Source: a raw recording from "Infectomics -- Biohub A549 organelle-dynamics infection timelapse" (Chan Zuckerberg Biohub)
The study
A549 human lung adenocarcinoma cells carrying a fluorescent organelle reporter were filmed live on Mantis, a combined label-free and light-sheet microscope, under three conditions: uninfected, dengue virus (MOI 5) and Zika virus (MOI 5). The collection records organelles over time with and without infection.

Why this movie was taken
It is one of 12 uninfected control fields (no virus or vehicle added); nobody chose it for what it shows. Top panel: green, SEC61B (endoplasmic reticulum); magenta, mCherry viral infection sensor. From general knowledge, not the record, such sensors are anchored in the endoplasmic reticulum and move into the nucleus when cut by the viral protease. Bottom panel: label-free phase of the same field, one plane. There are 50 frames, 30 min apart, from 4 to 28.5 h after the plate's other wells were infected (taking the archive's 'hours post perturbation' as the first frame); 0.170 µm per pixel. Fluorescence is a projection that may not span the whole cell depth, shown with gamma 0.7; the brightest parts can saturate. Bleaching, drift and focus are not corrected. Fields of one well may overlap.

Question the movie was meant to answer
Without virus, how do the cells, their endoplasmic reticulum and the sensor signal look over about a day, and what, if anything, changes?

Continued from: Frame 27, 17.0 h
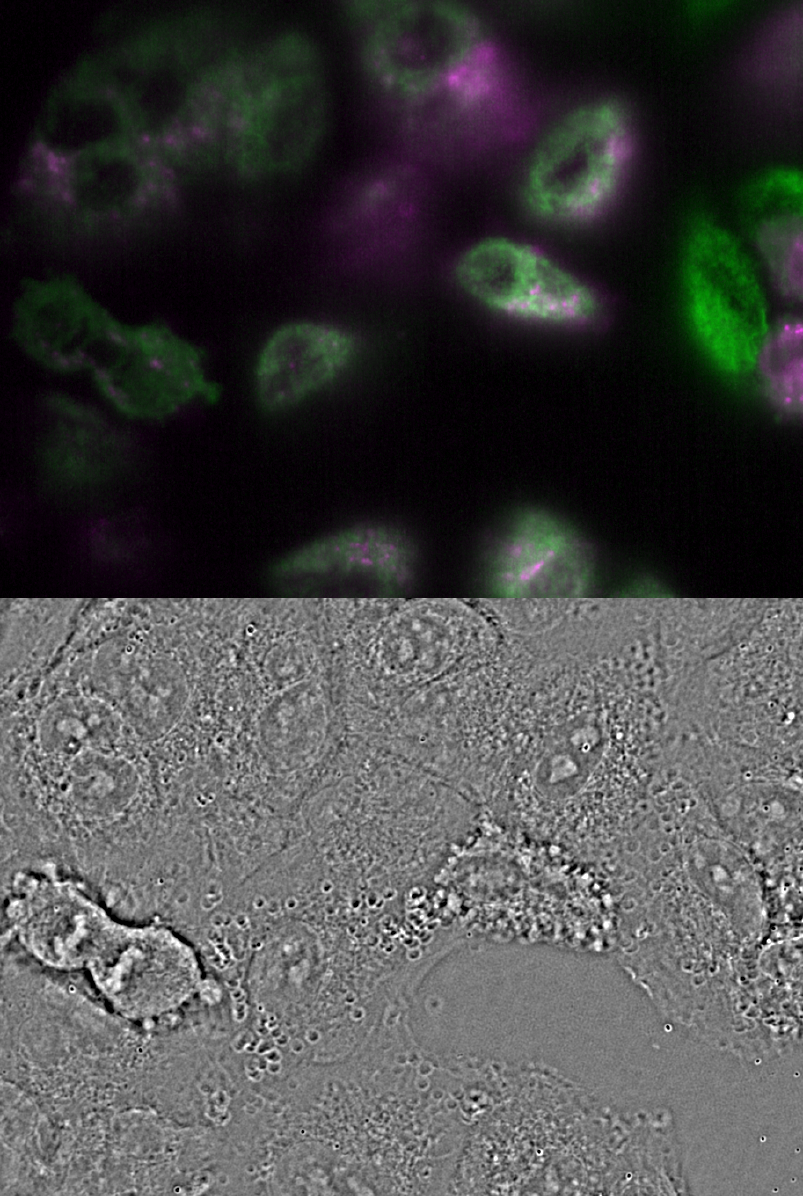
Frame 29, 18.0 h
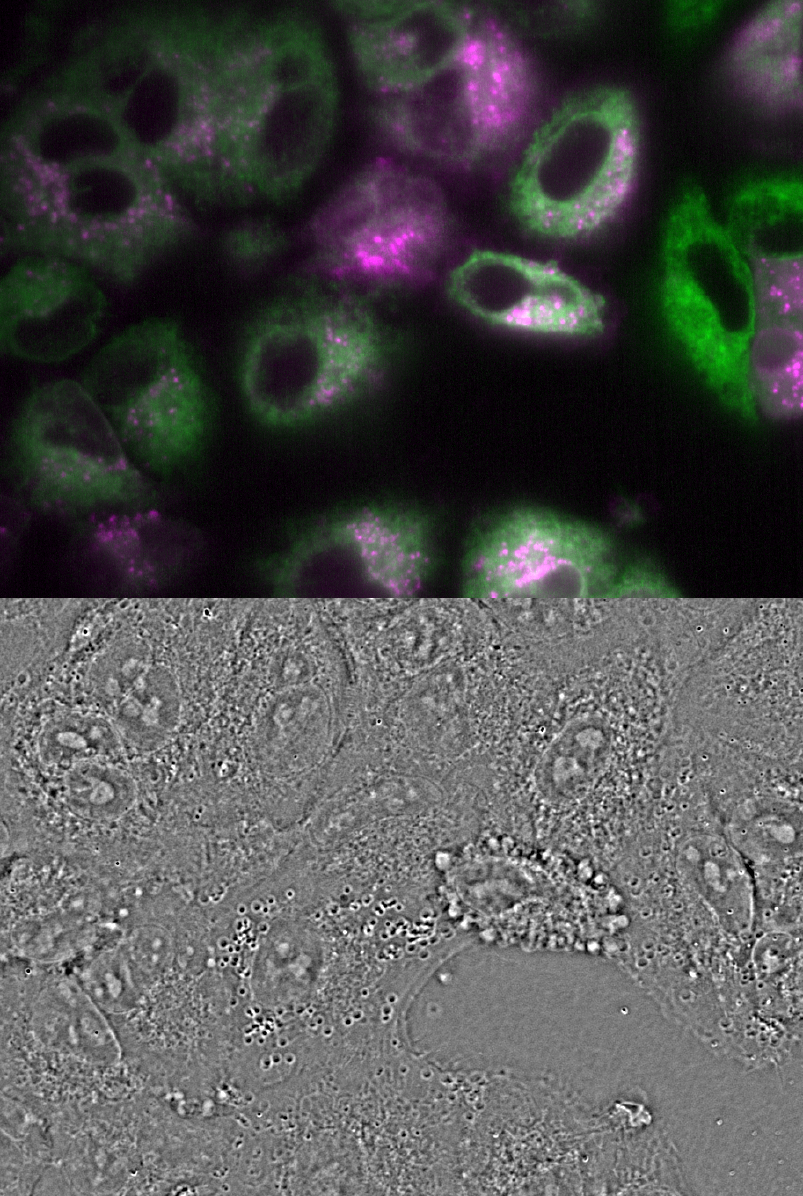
The left-edge cell has finished dividing and its daughters are already rejoining the sheet. By 17.5 h two cells replaced the waisted pair, each with SEC61B around a dark nuclear area, so envelopes had largely re-formed within half an hour of furrowing. By 18.0 h both are flat, with the thick margin gone, as adhesions probably rebuild. The sharper ER and puncta across the whole field are again a focus return. They also resolve the sensor streak below the gap into puncta clustered against a rimmed nucleus.

The granular cell's beaded margin grows more prominent, and small SEC61B-containing bumps appear along it at 18.0 h, favouring blebs over vesicles. Its cortex is probably contracting; early death is possible, but its ER stays intact and it remains attached. Its two nuclear profiles looked joined at 17.5 h, so the binucleate reading weakens and one lobed nucleus is again plausible.

At the gap's lower edge, a new refractile body with faint ER and sensor signal is perhaps a folded ruffle or a cell fragment. The gap barely changes.

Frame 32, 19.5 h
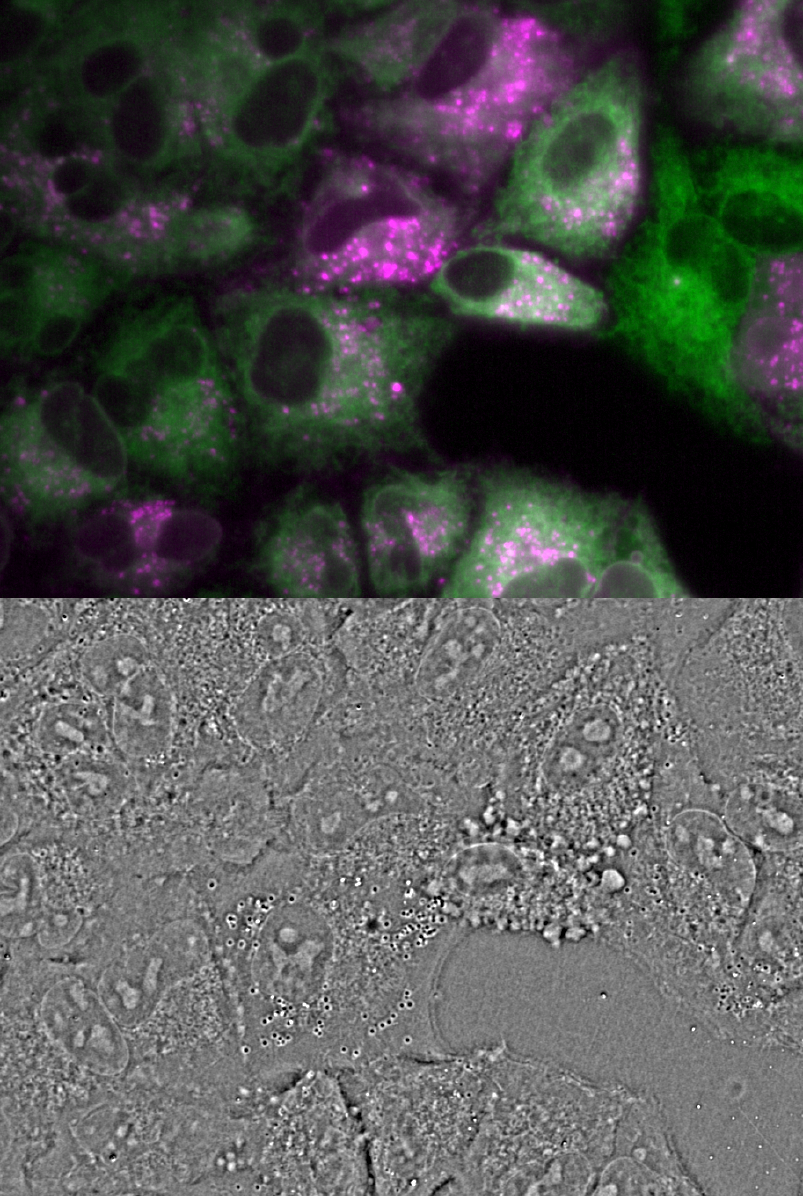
Proliferation continues: a spread cell beside the earlier daughters below the gap completes mitosis within an hour. Flat at 18.5 h, it is a near-sphere by 19.0 h, with radiating retraction fibres and ER displaced around a dark central zone, probably the spindle and chromosomes. By 19.5 h two daughters lie across a cleft, each receiving ER and sensor puncta, and ER already outlines nuclei. Rounding temporarily withdraws its spread margin.

The granular cell now shows one oval, ER-rimmed nucleus, with puncta-filled ER where the second profile had been. The two earlier profiles both had nucleoli in phase and looked joined at 17.5 h, so they were probably lobes of one nucleus, of which the smaller has been drawn in or lies outside this plane. Its SEC61B outline becomes smoother while larger refractile bodies persist outside it, so most are not ER-filled blebs; they may be ER-free blebs, shed vesicles or attached debris. It stays attached, with no sign of collapse.

The cell left of the gap advances slightly. Wider peripheral ER elsewhere largely reflects focus, and interphase nuclei remain mostly free of sensor.

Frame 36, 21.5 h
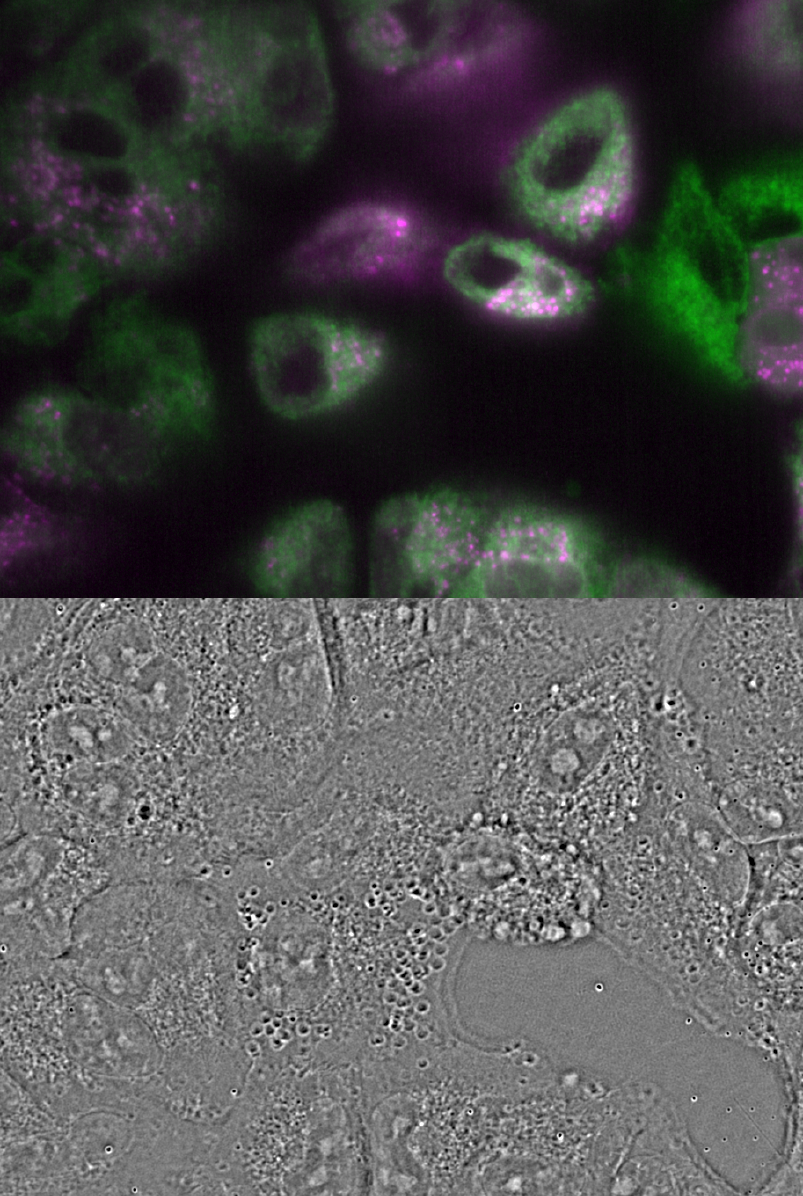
The sheet keeps its attachments while the gap slowly narrows, so the shrinking ER outlines do not mean that cells are retracting. SEC61B loses its peripheral mesh and puncta blur progressively from 20.0 h, yet phase shows continuous cytoplasm between nuclei; fluorescence has most likely drifted toward the cells' upper parts, missing thin lamellae. Cells around the gap spread a little: the left one advances, and margins to the right and below now enclose the far end in the field, probably through slow lamellipodial extension.

The newest daughters below the gap flatten, and the cleft between them in phase fades to a thin line, as adhesions probably rebuild. No new division is evident.

In the granular cell, a small, round ER-rimmed dark profile appears at 21.5 h beside the oval nucleus. Phase shows no matching nuclear outline or nucleoli there, unlike the larger second profile seen until about 15.5 h, so it may be a different structure such as a vacuole, although the top of a nuclear lobe also fits. The cell stays attached with intact ER. Interphase nuclei show no clear sensor accumulation, though the blur limits this reading.

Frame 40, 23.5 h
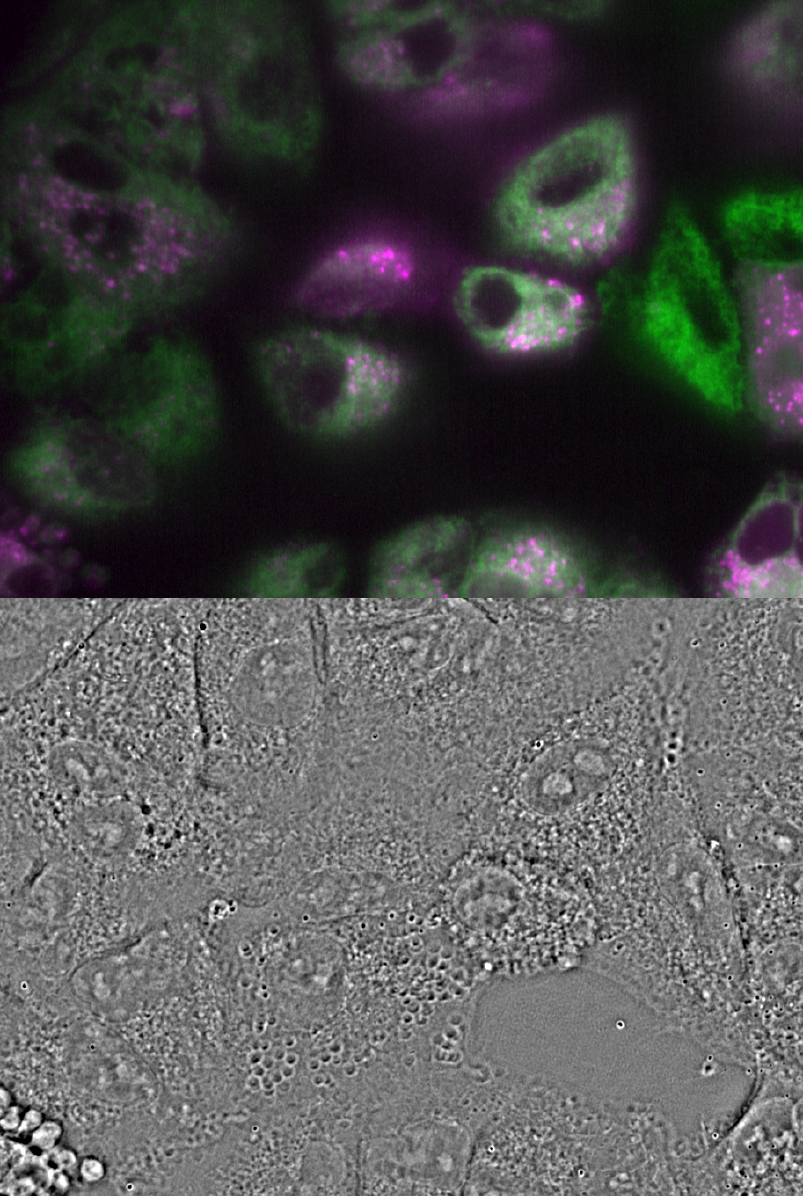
The sheet is closing its gap faster, even as one cell at its lower-left border probably begins to die. A sensor-bearing cell there becomes a cluster of refractile, sensor-containing blebs between 23.0 and 23.5 h. Apoptotic actomyosin contraction could cause this abruptly without virus, though vigorous blebbing at mitotic exit remains possible because most of the cell is out of view.

Mostly after 22.5 h, cells at the gap's right and lower margins advance, shortening the gap by roughly 10 µm. A sensor-rich cell with a large, ER-rimmed dark area, probably its nucleus, moves in from the right.

At upper left, a cell loses its nuclear outlines and gains a sharp margin by 23.5 h while its ER turns patchy, perhaps early mitosis.

The granular cell's second ER-rimmed profile stays small and round and shrinks after 22.5 h without matching nucleoli, so a vacuole now fits better than a second nucleus. Its cell stays attached with intact ER. The transient, field-wide dimming at 22.5 h is focus, not ER loss.

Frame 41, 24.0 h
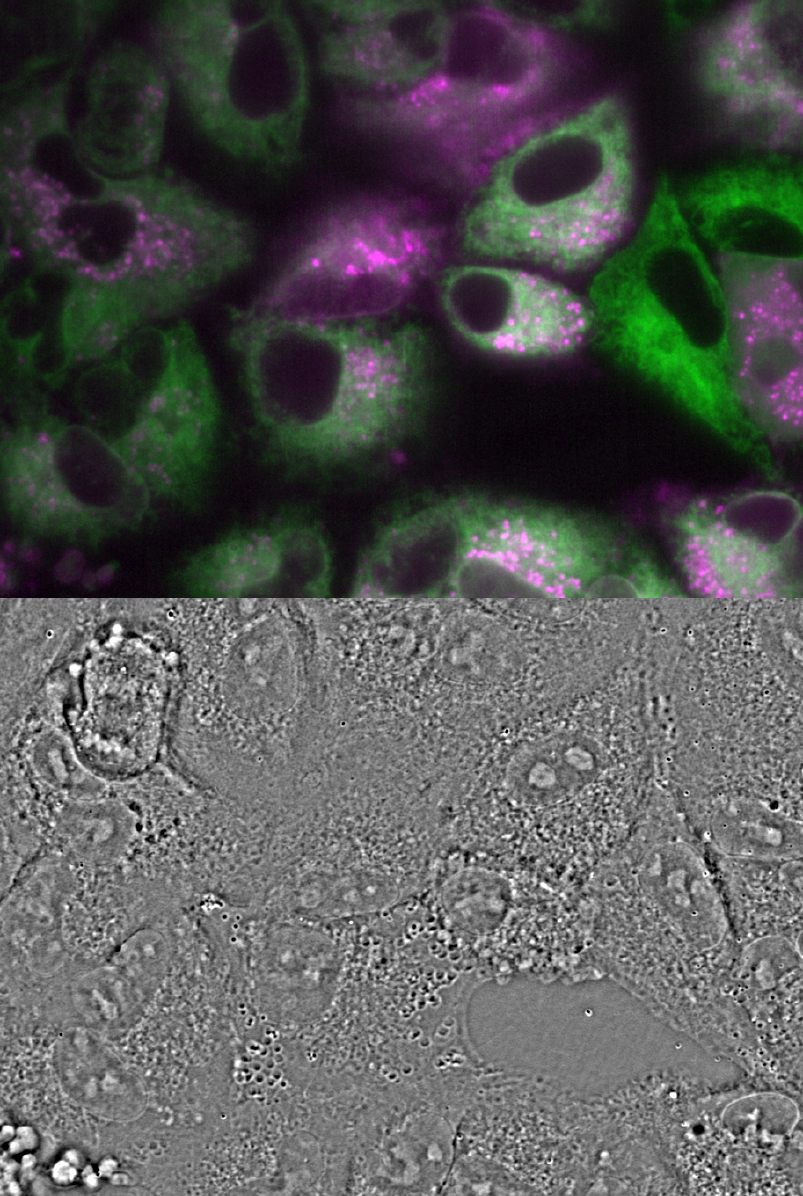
The sheet is still dividing: the upper-left cell suspected of early mitosis has now rounded. Within half an hour it drew into a thick, sharply bounded body with retraction fibres and small bleb-like beads at its rim, and its ER lies in layered bands around the cell interior. Cortical actomyosin tension and loosened adhesions probably drive this; the mitotic stage is unclear and no furrow is visible.

Cells at the gap's lower and lower-right margins advance again, narrowing its far end to a taper. The brightest SEC61B cell has networked ER reaching into its tip along this border. Sharper ER across the field is a focus return, and it shows interphase nuclei mostly free of sensor, as expected without virus.

The granular cell now has one clear nucleus and no second profile. Because this coincides with the focus return, the small vacuole-like body may have gone or may simply lie above the imaged level. The lower-left blebs persist with weaker sensor signal, so death remains likely but unproven.

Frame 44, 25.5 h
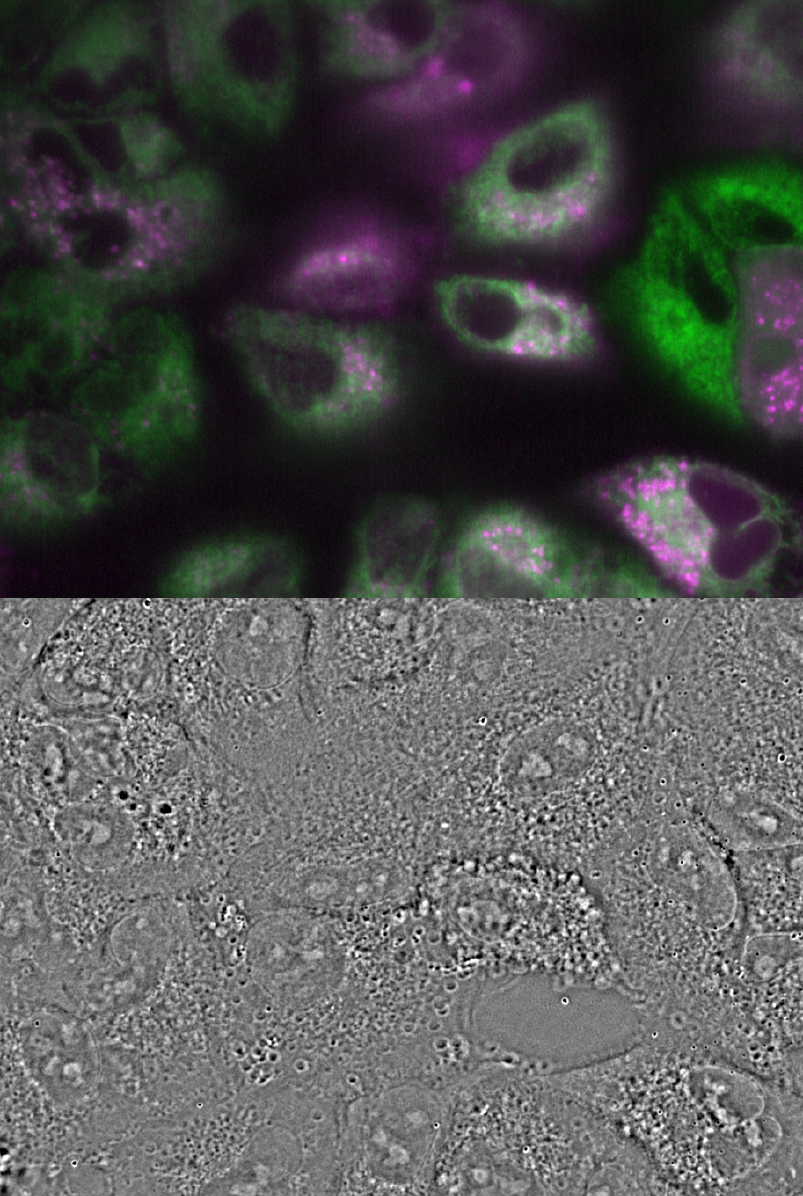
The upper-left cell has completed division, and its daughters rejoin the sheet. By 24.5 h two cells, each with an ER-rimmed nuclear profile, replace the rounded body; by 25.5 h they have lost the thick margin as adhesions probably rebuild.

The gap keeps closing at a fairly even pace, its bare area falling by about half since 24.0 h. Its tapered far end seals by 24.5 h as the lower-right margins come together, and the opening is shorter by over a third. The sensor-rich cell there now shows two ER-rimmed dark profiles, both apparently with nucleoli, so it is binucleate or has one deeply lobed nucleus.

The granular cell's small second profile returns at 25.5 h, just as peripheral ER dims field-wide with the upward focus shift, so a vacuole-like body probably persists high in the cell. Its granular margin is more prominent, but its ER remains intact.

The lower-left blebs have largely left view, leaving that cell's fate unresolved. Sensor elsewhere remains chiefly punctate.

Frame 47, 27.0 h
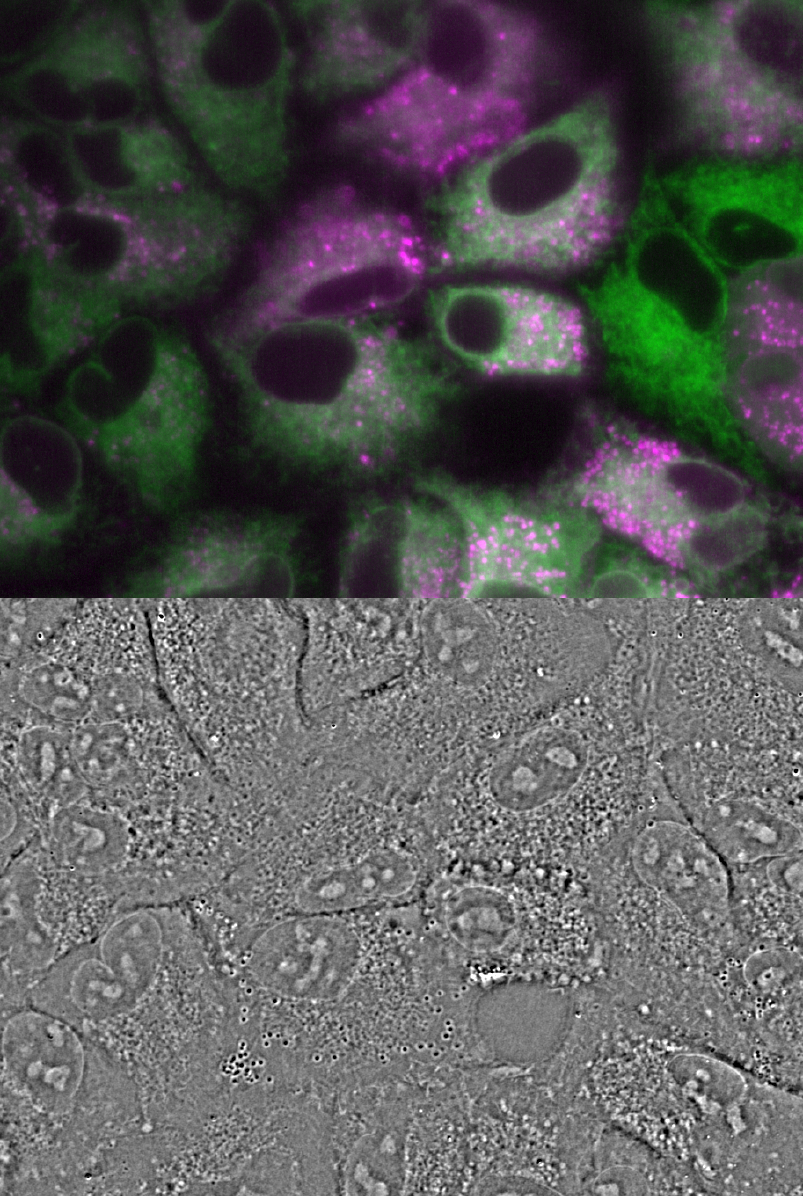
The sheet has nearly sealed its gap. Between 25.5 and 27.0 h the bare patch shrinks from about 25 to 14 µm long, mostly from its tapered end beside the bright SEC61B cell and the sensor-rich cell, while its width changes little. Thin lamellipodia probably do this, since ER and puncta trail behind the phase edge.

Peripheral ER and puncta sharpen across the field as focus moves toward the substrate. The granular cell's small profile fades out in step by 26.5 h, supporting a vacuole high in the cell. Its large refractile beads, prominent at 26.0–26.5 h, become less conspicuous, though a bright crescent now borders the gap, perhaps a ruffle or lifted edge. Its nucleus and ER stay intact, so death looks less likely.

Sharper focus also shows an interphase cell at left with a deeply notched nucleus, its ER rim following the cleft, so lobed nuclei occur here without virus. Most nuclei still exclude sensor, and no new division is evident.

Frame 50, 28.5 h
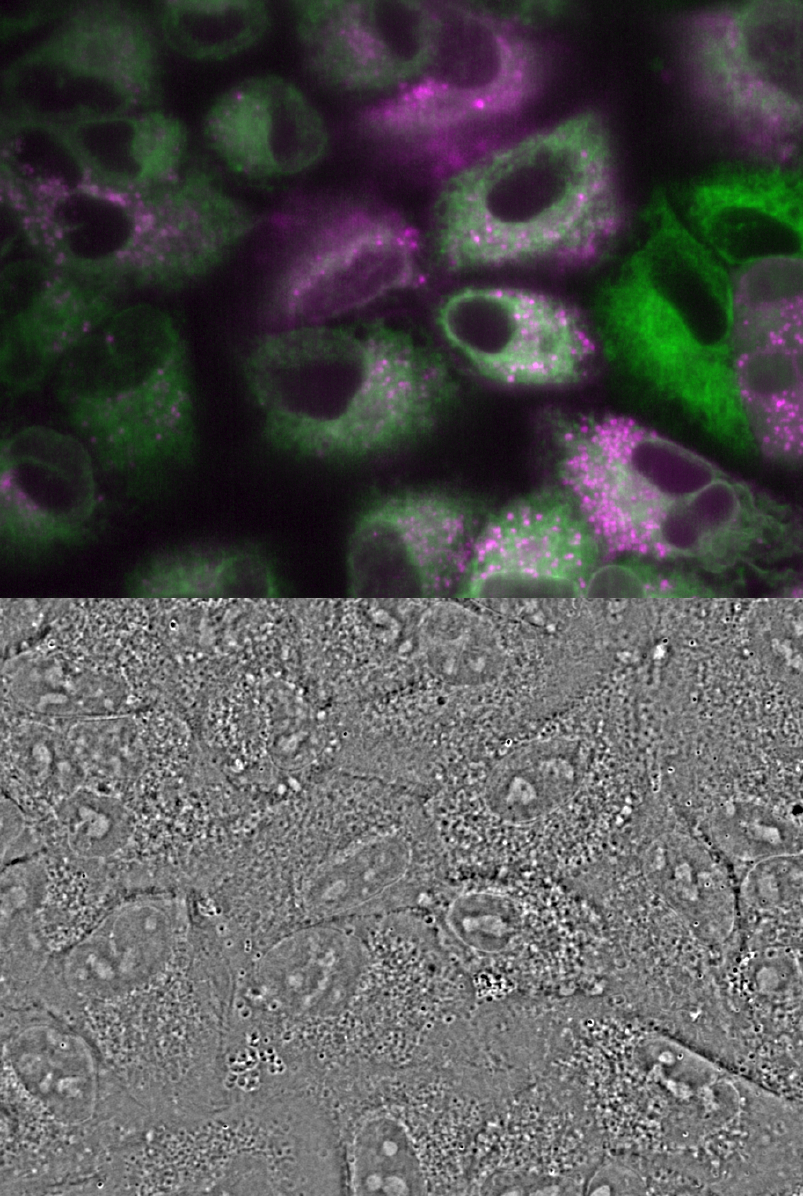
The sheet finishes closing its gap while still dividing. The bare patch shrinks by 27.5 h, is only a faint remnant at 28.0 h and cannot be made out at 28.5 h. ER remains sparse over the former opening, so thin, probably actin-driven lamellipodia have covered it ahead of the organelle-rich cell bodies.

At upper left, a flat cell with an indistinct nucleus at 27.0 h becomes a thick-edged oval by 27.5 h, its ER surrounding a dark central zone that probably holds chromosomes and spindle. Two daughters with ER-rimmed nuclear areas replace it at 28.0 h; by 28.5 h the lower one is flattening, with small beads still at its margin.

The granular cell's small profile flashes back at 28.0 h as focus shifts, again fitting a vacuole high in the cell. The sensor-rich cell's second nuclear profile now looks constricted, favouring irregular lobing, though several nuclei remain possible. Sensor stays mainly punctate; the haze over one central nucleus fits overlying membrane, so this uninfected day ends without convincing nuclear release.

